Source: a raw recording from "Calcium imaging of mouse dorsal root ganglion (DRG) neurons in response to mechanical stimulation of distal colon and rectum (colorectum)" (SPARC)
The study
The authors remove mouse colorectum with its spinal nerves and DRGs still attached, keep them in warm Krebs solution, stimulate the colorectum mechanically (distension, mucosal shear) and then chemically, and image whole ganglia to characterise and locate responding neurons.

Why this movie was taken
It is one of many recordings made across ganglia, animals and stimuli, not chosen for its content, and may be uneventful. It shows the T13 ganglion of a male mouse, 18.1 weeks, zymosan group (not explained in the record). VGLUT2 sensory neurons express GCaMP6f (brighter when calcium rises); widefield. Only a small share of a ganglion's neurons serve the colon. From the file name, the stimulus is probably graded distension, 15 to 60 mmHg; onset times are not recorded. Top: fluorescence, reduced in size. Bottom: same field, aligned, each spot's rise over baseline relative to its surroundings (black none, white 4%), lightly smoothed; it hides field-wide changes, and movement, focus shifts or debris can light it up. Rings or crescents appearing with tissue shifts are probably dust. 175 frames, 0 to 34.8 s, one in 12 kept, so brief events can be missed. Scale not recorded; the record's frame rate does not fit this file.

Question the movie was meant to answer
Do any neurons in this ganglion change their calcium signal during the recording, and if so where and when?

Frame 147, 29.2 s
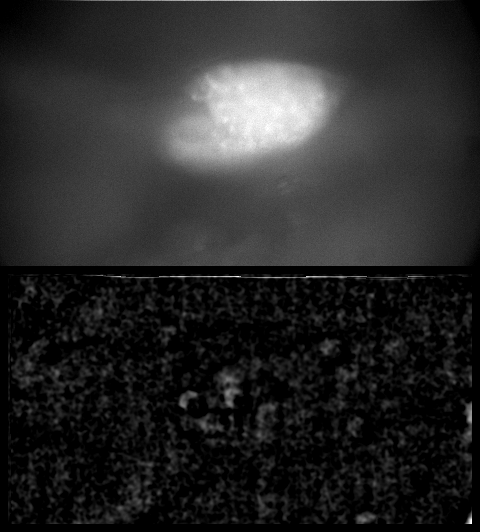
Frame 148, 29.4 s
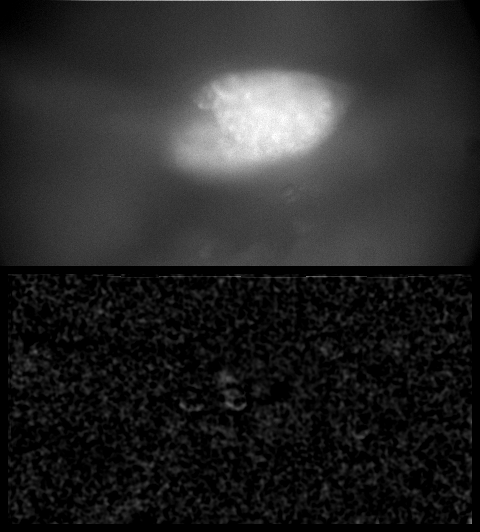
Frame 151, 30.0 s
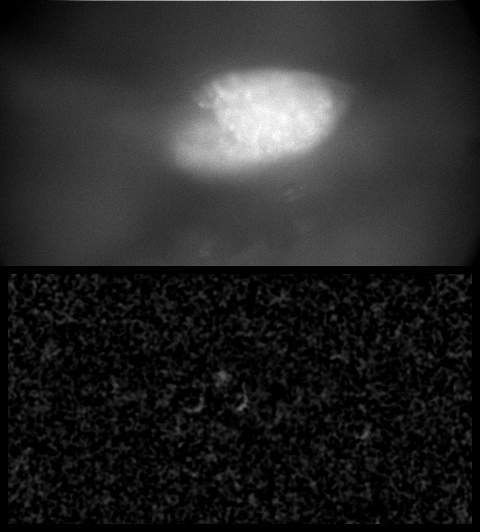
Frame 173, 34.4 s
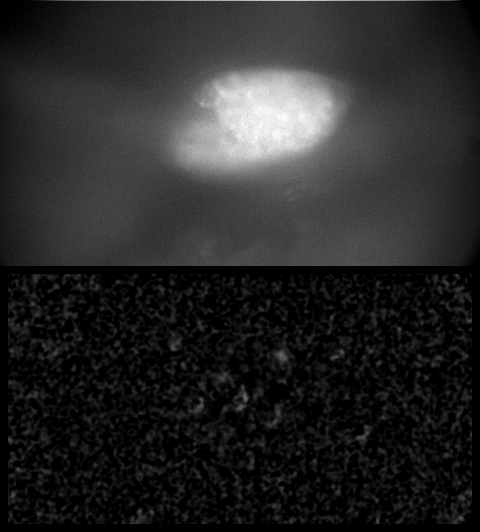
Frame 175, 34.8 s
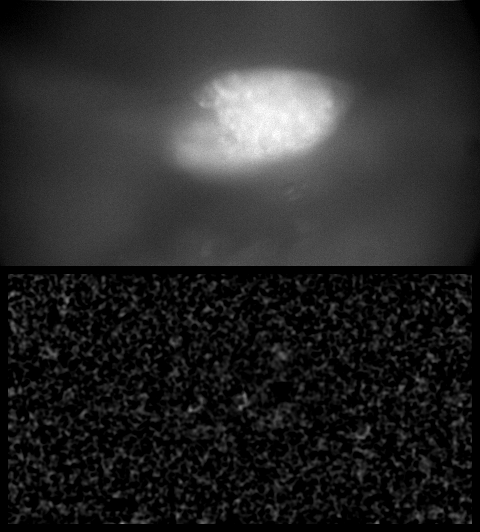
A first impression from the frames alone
Two nearby neurons give near-coincident calcium transients about 3 s after the last probable distension, and a third site follows. Seen: the second neuron is already faint at 31.8 s and peaks at 32.6-32.8 s. The first peaks at 33.0 s, both are near noise by about 34 s, and the fourth site rises from 33.2 s. The ganglion and dust crescents barely move. Both cells were near rest from about 30 s. Known from other work: neighbouring DRG neurons can be co-activated through satellite-glia gap junctions or cross-excitation, more so after inflammation. Inference: coupling, a shared delayed colonic event such as a contraction, or chance could each produce this, and the zymosan label makes coupling worth testing. One coincidence cannot separate them.

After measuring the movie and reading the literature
Late paired neuron flashes: real, coupling not shown
About three seconds after the strongest probable gut stretch ended, two separate sensory neurons in one mouse ganglion brightened within half a second of each other, but this happened once in one trial, each also fired without the other, and the overlap of the two is no closer than chance would often give.

The tests that would show a cause are missing: full-rate lags, repeats, blockers and a colonic pressure record. What follows is one coincidence in one trial.

Seen: two spots 26 px apart brighten together. In the deposited fluorescence, realigned independently, A2 and B reach half-rise at 32.1 and 32.3 s and peak at 33.0 and 32.6 s, by about 5% and 3%. C follows from about 33.3 s. The tissue is still, focus steady and control spots flat, so these are very probably calcium transients.

The "first neuron" needs correcting. The cell bright from the start, A1, fades to zero. The late flash is centred 4.9 px away while B stays in place, so a second overlapping cell, A2, is likely. A fixed two-source model improves the fit by only 2%, so this remains inference.

Coupling is weakly supported. By detected onsets, 1 of 5 A2 events and 1 of 3 B events coincide; B's largest response leaves A2 at rest, and A2's rises at 9-10 and 17.4-21 s leave B flat. Whole traces do not correlate, and so small a gap arises in 14-18% of shifted traces. In another zymosan ganglion, close pairs coincide in 6 of 16 cases against 3.5 expected, which leans the other way but could be shared light or motion.

Four motion plateaus agree with the published steps of 15, 30, 45 and 60 mmHg; the pressures are inferred. The published microscope records two planes together, and padding in Lyr1_2 tracks this movie's tissue shift, so it is very probably the second plane. There a cell that responded in the third step fires again at about 33.2 s. Thus 4 of 5 active cells with detected onsets start within about 1.5 s, 3-4.4 s after the last release. Cluster p values run from 0.028 to 0.35 with window and threshold, all chosen afterwards. A shared gut event is therefore a serious rival (39%), chance overlap remains slightly ahead (48%), and coupling is 8%. C also rises late in a shear recording while B is silent.

The zymosan label adds nothing: one animal, no matched saline test. The text read and searched in PMC7991386 does not report this. Glial coupling after colitis and DRG synchrony after nerve injury are known; neither is demonstrated here. The decisive test is repeated 60 mmHg steps at full frame rate, with colonic pressure or wall movement, and a longer record after release.

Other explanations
Shared delayed colonic event (after-contraction, refilling or flow), about 39%. For: four cells up to 64 px apart in two planes start 3-4.4 s after the last probable release; P, which responded by 12% in the third probable step, rebounds by about 3%; some cluster p values near 0.03-0.06. Against: onsets spread over about 1.5 s; one trial; no pressure or wall record; other windows not significant. Gaps between earlier steps were only about 1.7 s, so they cannot test a 3 s delay.

Coupling through gap junctions, satellite glia or cross-excitation, about 8%. For: half-rises 0.2 s apart; in one other zymosan ganglion close pairs coincide slightly more than expected (6 of 16 against 3.5), although shared out-of-focus light or motion could do this. Against: most events of each cell occur without the other; the pair is about 2.5 spot widths apart; the closer A1 does not join. Weak or occasional coupling is not excluded.

Optical, motion or processing artefact, about 3%. The L1 saline movie shows that motion-linked sites can fake synchrony (4 of 4 close and 9 of 11 distant pairs), but here the tissue is still, controls are flat and the spots are compact.

Light spread between cells, about 2%: two separate maxima with different histories.

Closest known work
Nearest opened paper by preparation: PMC7991386 (opened, most of text). Same group, preparation, indicator and stimuli; reports responses during distension and shear; no post-release coincidence found in its text.
PMC6513768 (opened, searched passages): GCaMP6f recordings of 791 lumbosacral colorectal afferents; reports spatial clustering, not coincident firing.
PMC4602093 (opened, searched passages): review; colonic inflammation increases satellite-glia gap-junction coupling and neuron-neuron coupling, using dye and electrical methods with blockers. It makes coupling plausible but is not a calcium-coincidence result after distension.
PMC9908980 (opened, searched passages): DRG synchrony after nerve injury, with purinergic mechanism tested; a different injury, in vivo.
PMC5017920 (Kim et al. 2016): not available, seen only as a reference.
PMC6288476: not opened.
What is left as new: one unreplicated cluster of late transients after the last probable distension in one T13 ganglion; no new mechanism.

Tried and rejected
Obligatory coupling: rejected by events of each cell alone. Lyr1_2 as an independent replicate: rejected, because its black stabilisation padding tracks the main movie's displacement (r=0.93 and 0.91) with a one-frame lag; its times were moved 0.2 s earlier. The same shift test does not link the two shear movies, so their simultaneity is unknown. Registration by phase correlation could lock to dust; redone by cross-correlation, result held (a check failed). A2 as a cell firing at every release: nothing follows the 22.9 s release. C onset at 29.3 s: shift recovery, removed in a check.

Could processing make it? The events were measured in the deposited fluorescence, not the smoothed bottom panel. Reduction in size and widefield projection can merge overlapping cells (A1/A2) and add out-of-focus light, but do not readily create two separated transient maxima. Keeping 1 frame in 12 hides the exact lag and brief events, and makes transients look more coincident than they may be. The short excerpt ends during C's rise. Baseline frames 152-158 make A2 read as low as about -1.6% during the last distension, a limit of the correction, so activity then is poorly measured.

